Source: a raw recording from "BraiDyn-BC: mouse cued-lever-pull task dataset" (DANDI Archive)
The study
25 water-restricted, head-fixed mice were trained over 15 sessions to pull a lever with the right forelimb within 1 s of a tone and hold it for water. The collection asks how cortex-wide activity relates to movement and to changes in behaviour during learning.

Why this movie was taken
It is one of many recordings, not chosen for its content: training day 8, male VGluT1-Cre::Ai162 mouse VG1-GC#116, awake. GCaMP6s in excitatory neurons reports population calcium, not single cells, through the intact skull. Olfactory bulbs are at top, visual cortex at bottom, left hemisphere on the left. Left panel: blue-excited fluorescence, fixed contrast. Right panel: blue minus violet dF/F against each pixel's 25th percentile in the clip, -3.2% (black) to +17.5% (white); some blood-flow signal remains on vessels and dim pixels are damped. 199 frames, 0 to 59.4 s, about 0.3 s apart, each averaging 9 raw frames, so faster changes are blurred. No scale. Tones (0.2 s): 3.8, 15.7, 20.8 and 32.8 s (pull too short, no water) and 37.9 s (successful; water at 38.1 s). Longest lever pull and licking: 38.0-45.3 and 38.0-43.9 s; pulls also occur without tones.

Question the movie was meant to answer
Does cortical activity change around tones, pulls, licking and water, and if so where and when?

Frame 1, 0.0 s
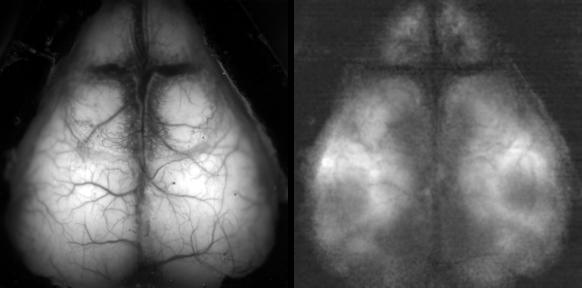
The dorsal cortex of this awake mouse lies under intact skull: olfactory bulbs in front, then motor and somatosensory fields, with retrosplenial cortex along the midline and visual cortex at the back. Excitatory neurons carry GCaMP6s, which brightens as spiking and synaptic drive let calcium in. Each pixel pools many cells and their neuropil, and the slow indicator smears brief bursts over a second or so. In a cued pull, sound should reach auditory cortex at the lateral edge, motor areas should help drive the right forelimb, mainly from the left hemisphere, and touch and proprioception should return to somatosensory cortex. Licking and water would engage orofacial fields. The recording tests whether these steps leave separable signals.

The cortex is already active, nearly four seconds before the first tone. Calcium is raised on both sides across the lateral somatosensory belt, probably its limb and face fields, and more weakly in frontal motor cortex. An oval patch within each belt, perhaps barrel cortex, stays lower, as do retrosplenial and medial visual areas. This near-symmetry suggests ongoing movement or spontaneous activity shared through callosal and thalamic circuits rather than a right-forelimb command alone; one frame cannot say which. Uneven raw brightness mostly reflects illumination, expression and vessels.

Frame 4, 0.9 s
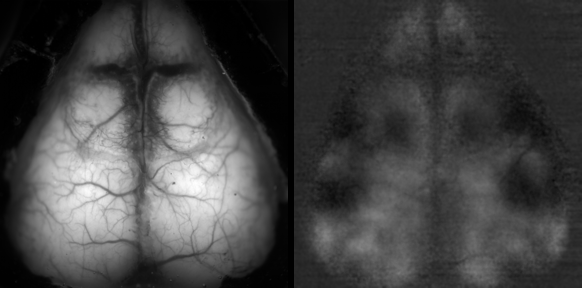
The excitatory burst is ending, and it ends unevenly. Lateral limb and face somatosensory cortex and frontal motor cortex lose most of their calcium signal on both sides within 0.9 s, with the steepest fall after 0.3 s. Because GCaMP6s takes several hundred milliseconds to dim, population firing there probably dropped near the start of the clip or before it.

Posterior cortex holds on longer. A band behind the low barrel-like patch strengthens at 0.3 s, and by 0.9 s the clearest remaining signal lies in posterior-lateral and visual areas. This could be activity passing backward from somatosensory to association and visual cortex, or simply slower decay there.

The barrel-like patches and a lateral frontal strip fall below their low-activity reference. Local firing may be suppressed, but blood volume rising after the burst could also darken them if the violet correction is incomplete. No tone, lever pull or lick has been recorded and body movement is low, so the burst is either spontaneous or the tail of a movement made before the clip began.

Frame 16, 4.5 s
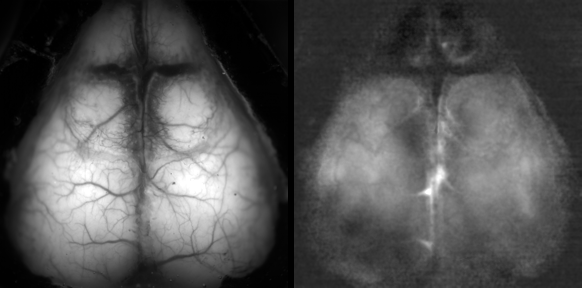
Excitatory activity has switched from a posterior pattern to a broad rise across frontal and somatosensory cortex after the 3.8 s tone. Before the tone, posterior-lateral, probably visual, cortex peaked near 1.5 s on both sides, much more strongly on the left, so slower decay alone cannot explain its earlier persistence. Lateral somatosensory cortex meanwhile sank far below reference until about 2.1 s, then recovered, consistent with suppressed firing plus residual blood signal.

A narrow lateral strip brightened by 3.3 s on the left and was bilateral by 3.9 s. Its start precedes the tone, so it is not purely a sound response.

Most of the rise appears between 3.9 and 4.2 s, as the mouse starts licking (4.0 s) and pulling the lever (4.2 s), with visual cortex and a left paramedian patch lagging. It therefore probably reflects mouth and limb movement, tactile feedback and arousal, although sound falls too close in time to be excluded. The intense midline signal follows the sagittal sinus and its veins, so it is probably venous blood changes or brain motion rather than retrosplenial firing, and blood may also inflate the cortical rise.

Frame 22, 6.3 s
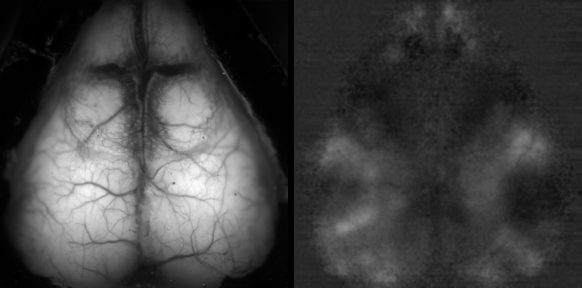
Excitatory activity is withdrawing from the broad rise and ending in the posterior cortex, as the opening burst did. Limb and face somatosensory cortex strengthens on both sides to a peak around 4.8-5.1 s, then frontal motor cortex fades first and is below reference by 6.3 s. The barrel-like patches drop out from about 5.1 s, leaving active cortex in front, medially and, on the left, in a narrow band behind. That band outlasts most of its surroundings, while patches in posterior-lateral visual cortex brighten as the rest fades. Because the untoned opening showed a similar order, this is probably a recurring movement- or arousal-linked sequence, not a response specific to the tone.

Both olfactory bulbs rise together at 5.4 s and largely fade by 6.3 s. Sniffing-driven mitral and tufted cell activity is possible, but so is blood flow. The midline signal nearly vanishes by 5.1 s while somatosensory calcium stays high, supporting a separate, vascular or motion-related source.

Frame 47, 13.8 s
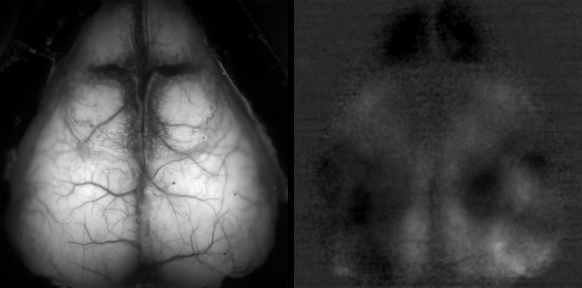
Somatosensory cortex completes further burst-and-withdrawal cycles with no tone, each close to a short uncued lever pull, so the recurring sequence follows movement or the arousal that goes with it. Both lateral belts drop below reference by 7.5 s and recover by 8.7 s, when a brief pull is recorded; limb fields rise weakly on both sides by 9.0 s. A focal patch in right medial somatosensory cortex, perhaps hindlimb or trunk, then stays active from about 9.3 s with the left posterior-lateral band. Limb and trunk fields on both sides join between 10.5 and 11.4 s, as body movement rises and pulls occur at 10.4 and 10.8-11.1 s. The sinus flashes at 10.5 s. Frontal cortex contributes little, so a large frontal motor signal is not needed for these small pulls.

By 12.6 s the belts have fallen far below reference, deepest on the right. Reduced firing plus delayed blood inflow could both contribute. Activity then shifts to paired retrosplenial strips, right posterior-lateral visual cortex and paired anterolateral frontal patches, which also rose in the trough near 8 s.

The olfactory bulbs climb to a peak at 12.0 s, then collapse well below reference by 12.6 s. So abrupt a fall fits undersampled breathing, brain motion or blood volume as well as bulb firing.

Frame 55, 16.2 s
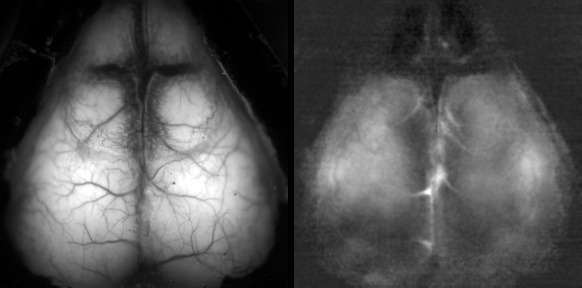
Excitatory cortex goes quiet and then re-engages broadly around the second failed-pull tone. The retrosplenial strips and right posterior-lateral cortex fade by 14.7 s, and at 15.0-15.3 s most of the cortex is near or below reference. Between 15.3 and 15.9 s, frontal and somatosensory fields rise on both sides, led by a narrow right lateral strip. By 16.2 s the left somatosensory belt has become broadly active, while visual cortex lags.

This repeats the frontal-somatosensory rise after the first tone. A faint rise in frontal and medial cortex at 15.3 s may precede the 15.7 s sound, so preparation, arousal and early movement remain possible. The main rise coincides with licking, recorded from 15.9 s, and starts before the lever pull, recorded from 16.3 s. Lever feedback therefore cannot start it, and the broader left response at 16.2 s overlaps at most the very beginning of the pull; motor preparation, reaching and mouth movement are better candidates.

The sinus and its tributary veins light up by 15.9 s, with licking and before the pull, probably too fast for tone-evoked neurovascular flow. This favours brain motion or a movement-linked venous pressure change over local firing.

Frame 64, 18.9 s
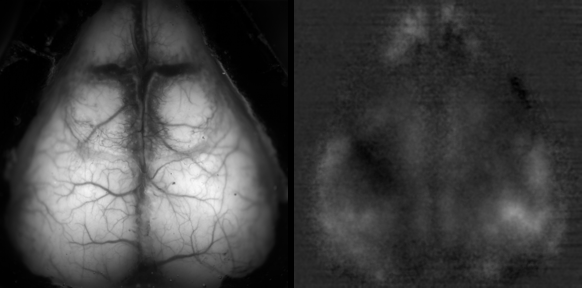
Excitatory cortex reaches a strong bilateral somatosensory peak about 1.1-1.4 s after the tone, then withdraws toward posterior cortex as before. Limb and trunk fields and lateral, probably face-related, foci are strongest at 16.8-17.1 s, while medial frontal cortex stays lower. The barrel-like patches drop out by 17.1-17.4 s, and most of the burst is gone by 18.6 s. Right posterior-lateral cortex meanwhile brightens from 18.0 s, so slow indicator decay alone cannot explain this late stage.

The ending is lateralised. A left frontal patch, perhaps forelimb or orofacial motor cortex, outlasts its right counterpart until 18.6 s, and left somatosensory cortex then falls deepest below reference. Right-forelimb control and feedback could contribute, with delayed blood inflow deepening the dip, but one trial cannot establish this.

The olfactory bulbs again brighten after the cortex, by 17.4 s, suggesting a recurring arousal, breathing or blood-volume change. The venous midline signal weakens while somatosensory cortex peaks, again separating the two.

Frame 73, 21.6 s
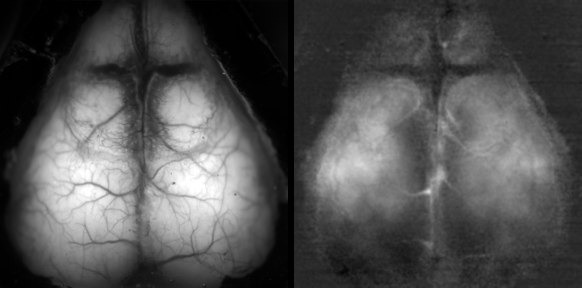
Excitatory cortex passes through a quiet period, broken by a weak rise at 19.5-19.8 s, then re-engages around the third failed-pull tone at 20.8 s. The somatosensory dip is bilateral by 19.2 s and deepest on the right at 20.4 s, so the earlier left-heavy dip is weak evidence for right-forelimb feedback. Right posterior-lateral cortex outlasts most areas, fading by 20.4 s.

A left lateral, probably somatosensory, patch appears at 20.7 s. That frame's averaging may overlap the tone, so its order relative to the sound is uncertain. By 21.0 s, as licking starts and the pull follows at 21.1 s, frontal motor cortex has joined on both sides. By 21.6 s both somatosensory belts are high, more so on the left, while visual and paramedian cortex lag. The left bias fits right-forelimb control and feedback, with licking, arousal or body movement probably adding the bilateral part.

The sinus and veins light up abruptly by 21.0 s, as around the earlier tones, favouring movement or venous pressure. The olfactory bulbs rise and fall markedly within a few frames and differ between sides, as undersampled breathing would make them.

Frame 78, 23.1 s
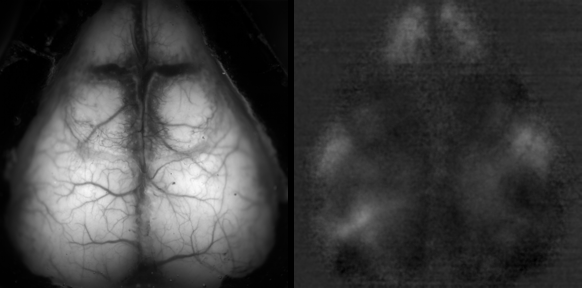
Excitatory activity peaks in somatosensory cortex 1.1-1.4 s after the tone, as in the previous trial, then collapses within about a second. The peak shifts sides: the left belt leads at 21.6 s, but by 22.2 s right limb and trunk fields are stronger while frontal motor cortex fades on both sides. The early left bias therefore cannot be read simply as right-forelimb control; bilateral posture or body movement, or callosal spread, probably contributes.

By 23.1 s activity survives mainly in paired lateral, probably face-related, foci and a left posterior band. The band brightens from 22.2 to 22.8 s as its surroundings dim, which suggests renewed local drive rather than slow indicator decay. The right barrel-like patch again falls early.

The venous signal is almost gone by 22.2 s, before somatosensory calcium falls. Both olfactory bulbs stay raised from 22.2 to 23.1 s, so undersampled breathing alone explains their changes less well than I suggested; arousal-linked sniffing or blood volume remains possible.

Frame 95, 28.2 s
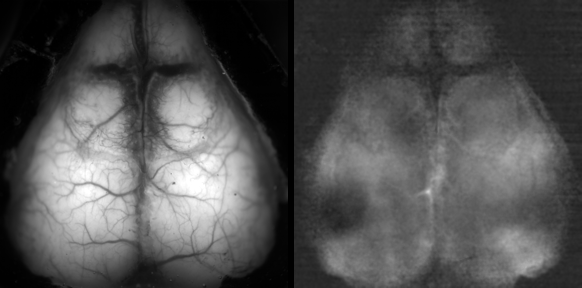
Excitatory activity moves fully into visual cortex, then gives way to a broad frontal and somatosensory rise without any tone. Left posterior visual cortex is active by 24.0 s. By 24.9 s both sides are engaged, the right so strongly that it exceeds the display range, while somatosensory and frontal cortex stay low. Body movement is near its minimum and no visual stimulus is described, so this is probably a spontaneous or arousal-linked burst, though eye movements could contribute. Its localised, sub-second growth favours firing over blood flow.

A brief lever pull at 25.6 s is followed by a weak widespread rise at 25.8-26.1 s. As visual cortex fades by 26.4 s, a right medial somatosensory patch, perhaps hindlimb or trunk, and both lateral, probably face-related, foci stand out. Most of these decline by 27.3 s.

Visual cortex then surges again on both sides at 27.6 s, while a band in front of it is below reference. At 27.9 s, as an uncued pull begins with no recorded licking, the sinus flashes and frontal and somatosensory cortex start to rise. By 28.2 s they are high bilaterally, sparing the left barrel-like patch, and the sinus is already fading. A lever pull therefore reproduces the combined pattern without tone or licking.

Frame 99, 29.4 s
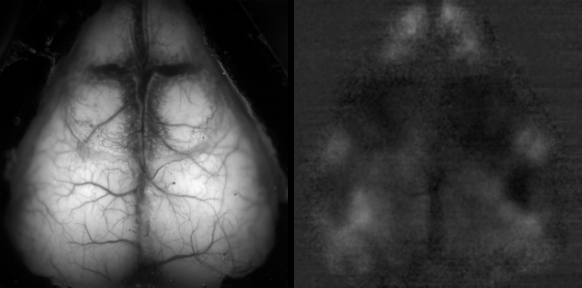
Excitatory cortex runs through the whole burst-and-withdrawal sequence without a tone, in about 1.5 s from its start at 27.9 s. Limb and trunk somatosensory fields peak on both sides by 28.5 s, slightly stronger in a right focus. Frontal motor cortex fades first and is below reference by 29.4 s. What remains is the paired lateral, probably face-related, foci, the left posterior band and a weaker right one. The sequence spans an uncued lever pull recorded from 27.9 to 28.9 s, and matches the endings after tones closely, so this order probably reflects movement or arousal rather than sound.

The barrel-like patches behave differently on the two sides. The left starts low and partly fills in by 28.8 s, while the right drops out within an active surround and is far below reference by 29.4 s. Local suppression could do this, with blood inflow deepening the dip.

Both olfactory bulbs brighten by 28.5 s, with the somatosensory peak rather than after it, and outlast frontal activity. The sinus signal is already gone by then, although the pull continues, so neither the bulb rise nor the lever hold simply follows the venous change.

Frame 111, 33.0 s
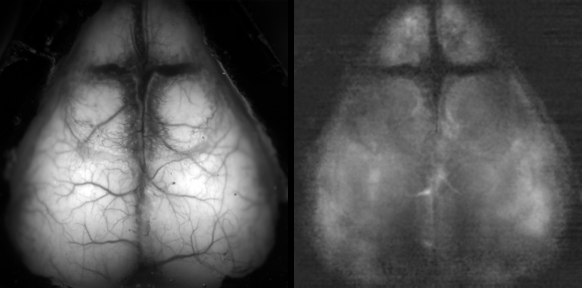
Excitatory cortex moves from a deep post-burst trough into a focal, probably whisker-related state, then a global rise around the fourth tone. Both somatosensory belts are far below reference at 30.0 s, with weak retrosplenial strips and a left visual patch remaining. From 30.6 s on the right, and on both sides by 31.2 s, the barrel-like patches that usually drop out become the most active cortex, peaking near 31.8 s. Paired medial frontal patches rise with them. No pull or lick is recorded and body movement is minimal at 30-32 s, so whisking is plausible, though no whiskers are seen. In other work, whisking-related activity in barrel cortex depends on thalamus and secondary somatosensory cortex more than on whisker motor cortex (PMC10860602), so the frontal partners need not drive the patches. The patches' earlier dips look state-dependent.

By 32.4 s, before the 32.8 s tone, activity has spread into neighbouring somatosensory cortex, so part of the rise precedes the sound. By 33.0 s, as licking starts, frontal cortex has joined, visual cortex lags, and the sinus and veins light up, again suggesting movement or venous pressure. The bulbs, dark from 30.0 to 32.1 s, brighten too, consistent with an arousal, breathing or blood-volume change.

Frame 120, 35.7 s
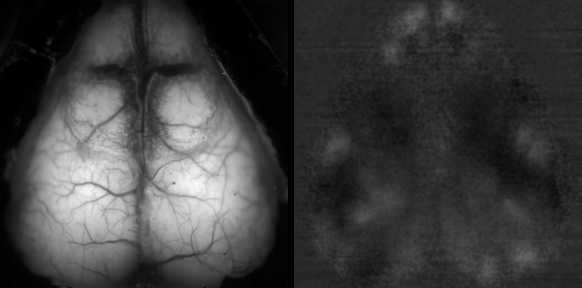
Excitatory cortex completes its strongest tone-linked burst so far, then withdraws in the familiar order. By 33.3-33.6 s both hemispheres are high, but left somatosensory cortex, probably its forelimb field, leads and exceeds the display range, at about 17% against 9-11% on the right. Right limb and trunk fields catch up by 34.2 s as frontal motor cortex fades. The left also led, less strongly, early after all three previous tones, whereas the uncued pull of the same right forelimb at 27.9-28.9 s was nearly symmetric. Right-forelimb control and feedback therefore remain a candidate for the early left bias, but a right-forelimb pull alone does not ensure it; licking from 33.0 s and general movement or arousal probably add the bilateral part.

By 34.8 s the barrel-like patches are dropping out. At 35.4-35.7 s the paired lateral foci, left posterior band and small visual patches remain, while frontal cortex lies near or below reference.

The sinus peaks at 33.3-33.6 s and nearly clears by 33.9-34.2 s, again before most somatosensory calcium falls. The bulbs go from bright to very dark and back within 1.2 s, so undersampled breathing or brain motion explains them better than the slow arousal or blood-volume change I favoured at 33.0 s.

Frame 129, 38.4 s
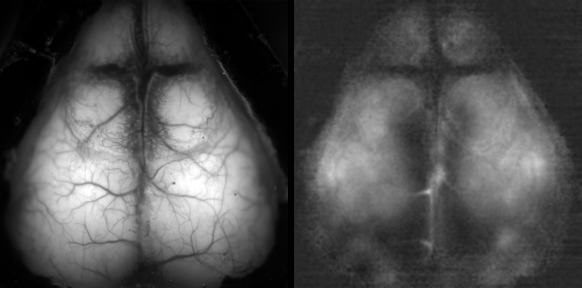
Excitatory cortex repeats the path it took before the fourth tone: a post-burst trough, a focal barrel-like state, then a broad bilateral rise. The lateral foci are gone by 36.0 s, leaving mainly right posterior-lateral visual cortex. By 37.2 s both barrel-like patches are active, stronger on the left, with faint medial frontal partners, and they peak near 37.5 s, before the 37.9 s tone. This second appearance supports a recurring, probably whisking state, perhaps one of alert waiting.

At 37.8 s the sinus and veins light up as frontal cortex starts to rise, but that averaged frame may span the tone and the start of the pull. By 38.4 s frontal and somatosensory cortex are high on both sides, with visual and left paramedian cortex lagging. The rise is nearly symmetric despite a right-forelimb pull, which weakens the left-bias argument; licking, posture and arousal probably add bilateral drive. With pull, licking and water starting within 0.1 s, a separate reward response cannot be isolated yet.

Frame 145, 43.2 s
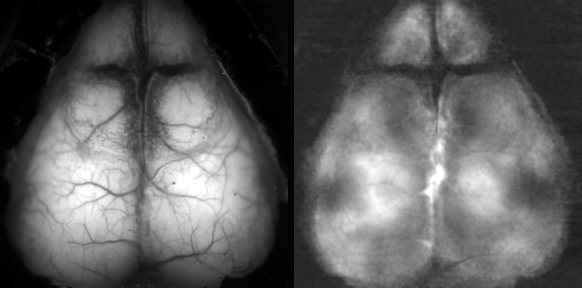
Excitatory cortex now stays engaged for nearly five seconds instead of collapsing soon after its peak, matching the long pull and licking. Frontal and somatosensory fields peak near 39.3 s, then ease but remain above reference. The paired lateral foci stay clear until 40.8 s, consistent with face or mouth feedback during licking, while limb and trunk fields persist as rounded medial patches, plausibly from sustained posture and forelimb load.

The barrel-like patches and nearby posterior-lateral cortex instead sink, darkest around 40.8-42.3 s on both sides. Less whisker drive, local suppression and blood inflow are all possible.

By 43.2 s limb and trunk fields strengthen, more so on the left, and visual cortex and the bulbs are also high. This precedes the recorded end of licking, so it may reflect a movement or arousal change, with blood contributing. The sinus stays lit throughout, tying its signal to ongoing movement or venous pressure rather than onset alone. Water's effect remains inseparable from licking and holding.

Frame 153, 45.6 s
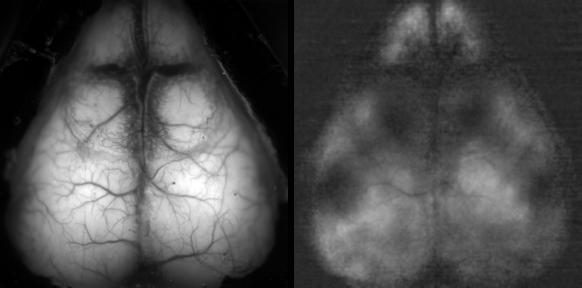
Excitatory cortex leaves its prolonged engagement in steps, and in much the same order as after brief bursts. Around the end of licking (43.9 s) the sinus signal collapses between 43.5 and 44.1 s, and frontal cortex starts to fade, while limb and trunk fields stay high through 44.7 s. In this trial the venous signal therefore follows licking or associated body movement better than static lever holding, refining my last note.

Before the recorded end of the pull (45.3 s), the left forelimb field, about twice as strong as the right at 43.8 s, declines from 44.1 s and loses its lead by 45.0 s, while right limb and trunk activity persists. This is consistent with fading right-forelimb load, but starts about a second before release. By 45.6 s medial frontal patches have returned almost to reference. The left posterior band stays strong until 45.3 s, then weakens, leaving diffuse posterior activity and faint lateral foci.

This withdrawal comes over 6 s after the tone, so it probably follows the end of movement or arousal rather than a fixed delay after sound. The bulbs peak at 45.0 s and halve by 45.6 s, perhaps with sniffing or a blood-volume change.

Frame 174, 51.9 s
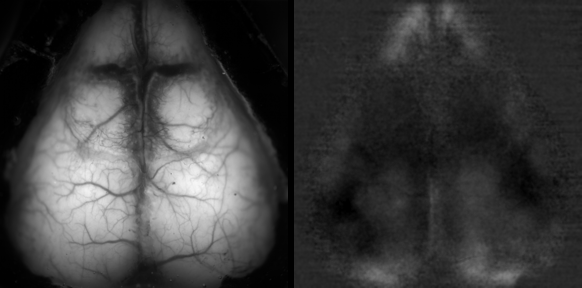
Excitatory cortex cycles through the focal barrel-like state and a global burst again, this time with no tone. Posterior and right limb activity fades through 46.8 s. By 47.7 s the left barrel-like patch, dark during the long pull, is active with a weaker right partner; it peaks near 48.0 s, and both still stand out at 48.6 s with faint medial frontal patches.

A very brief lever pull at 48.6 s is followed by the sinus lighting up and somatosensory cortex rising by 48.9 s, and an uncued pull from 49.3 to 50.3 s, with licking at 49.3-49.6 s, accompanies the burst. Frontal and somatosensory cortex are high on both sides at 49.5-49.8 s. By 51.0 s frontal cortex and the barrel-like patches have dropped out, leaving limb and trunk fields, lateral foci and posterior bands. At 51.9 s only posterior visual edges remain clearly active.

This third barrel-to-burst transition ends in a self-initiated pull and licking rather than a tone, so my "alert waiting" idea is not specific to an upcoming tone but may still apply before movement. Whisking remains plausible, but the bulbs dim during the barrel-like state, as before the fourth tone, giving no sign of the vigorous sniffing that often accompanies exploratory whisking.

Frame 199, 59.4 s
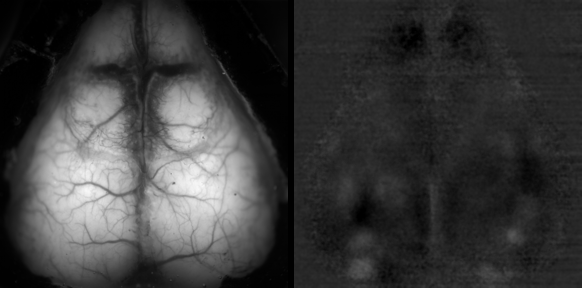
Excitatory cortex runs through two more rounds of activity without a tone, both with uncued lever pulls, then goes quiet. By 53.1 s, during a pull at 52.9-53.3 s without licking, frontal and somatosensory fields are high on both sides, with the sinus and veins lit and visual cortex lagging, only 1.2 s after the posterior-only stage. No clear barrel-like state is seen first, so it is probably not an obligatory step towards a burst.

By 54.3 s frontal cortex and the barrel-like patches have dropped out, while the bulbs are bright. The patches return with medial frontal partners at 55.8 s, again probably whisking. Two short pulls follow at 56.3 and 57.2-57.5 s. The sinus lights weakly at 56.4 s, and limb and trunk fields rise by 57.0 s and peak at 57.6-57.9 s, but frontal cortex stays low throughout, so small pulls need no broad frontal rise. The left limb field and posterior band outlast their right counterparts at 58.2 s, leaving small posterior foci and dark bulbs by 59.4 s.

Cortical activity does change around cued pulls, but repeats with untoned pulls favour movement or arousal over sound. One rewarded trial cannot isolate water's effect.

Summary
Excitatory neurons across the dorsal cortex of this awake mouse load with calcium in recurring, mostly bilateral bursts. In the commonest sequence, frontal motor and somatosensory fields rise together while visual cortex lags. Somatosensory limb and trunk fields peak, frontal cortex fades first, and activity ends in lateral, probably face-related, foci and posterior cortex. The belts then often fall below reference, through reduced firing, delayed blood inflow or both.

Versions of this followed the tones at 3.8, 15.7, 20.8 and 32.8 s, and also ran without tones during uncued lever pulls near 27.9-29.4, 48.9-51.9 and 52.9-54.3 s; shorter pulls near 8.7-11.7 and 56.3-57.5 s came with limb activity but little frontal activity. Around the successful pull, frontal and somatosensory cortex rose by 38.4 s and stayed engaged until about 44-45 s, while the barrel-like patches sank; withdrawal came as licking and pulling ended. Between bursts, visual cortex was active alone (24.9 and 27.6 s), or barrel-like patches rose with medial frontal partners (31.8, 37.5, 48.0-48.6, 55.8 s), probably during whisking. By 59.4 s most cortex was quiet.

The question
Partly answered. Frontal and somatosensory cortex rise on both sides around all five tones and their pulls, peaking 1.0-1.4 s after the sound (4.8-5.1, 16.8-17.1, 21.9-22.2, 33.6-34.2 and 39.0-39.3 s). Licking starts within 0.2 s of each tone and the pull within 0.6 s, and the main rise comes with them. The successful trial (38.4-45.3 s) lasts much longer, matching its long pull and licking. Some rises begin before the sound (3.3 and 32.4 s), and similar bursts accompany uncued pulls. In 2 s steps, somatosensory activity follows body movement closely (correlation about 0.9), while visual cortex barely does (about 0.2). Movement and arousal therefore explain the bursts better than sound; a resting recording of another mouse, without tones, also shows bursts around many of its pulls. Left somatosensory cortex leads early after all four failed-pull tones and is about twice the right late in the successful hold (43.8 s), but that pull's onset and an uncued pull (28.5 s) are nearly symmetric, so right-forelimb drive remains tentative. Pull, licking and water nearly coincide in one rewarded trial; failed trials also include licking, but only briefly, so water's effect cannot be separated.

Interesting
1. Barrel-like patches and medial frontal cortex rise together between bursts (31.8, 37.5, 48.0-48.6, 55.8 s), mostly while the body is still, yet the patches sink during the long pull. Cortex may alternate between whisking and limb- or mouth-engaged states. The alternation is fairly clear; whisking is a guess. Whisker video, with silencing of thalamic or secondary somatosensory input, which carries whisking activity to barrel cortex in other work (PMC10860602), would test it.

2. Posterior cortex often brightens as somatosensory cortex withdraws (1.5, 18.3, 22.5 s), or bursts alone while the body is nearly still (24.9, 27.6 s), too actively for slow indicator decay alone. Activity may travel backward, or visual areas may respond to changing arousal or eye movement. I am moderately confident in the order, not the cause. Faster sampling with pupil and eye tracking, then silencing somatosensory cortex, could distinguish these.

3. The sagittal sinus and veins light up at the start of licking or pulling, with or without a tone, and usually clear before somatosensory calcium falls, but stay lit through the long licking bout until 43.5-44.1 s. On training day 1 the same mouse's sinus cleared within about a second while licking and pulling continued, so licking alone does not sustain it. Movement could shift venous pressure or the brain itself. Dissociation from calcium is well supported; the mechanism is uncertain. Separate violet traces, a GFP control mouse and body-movement tracking would help.

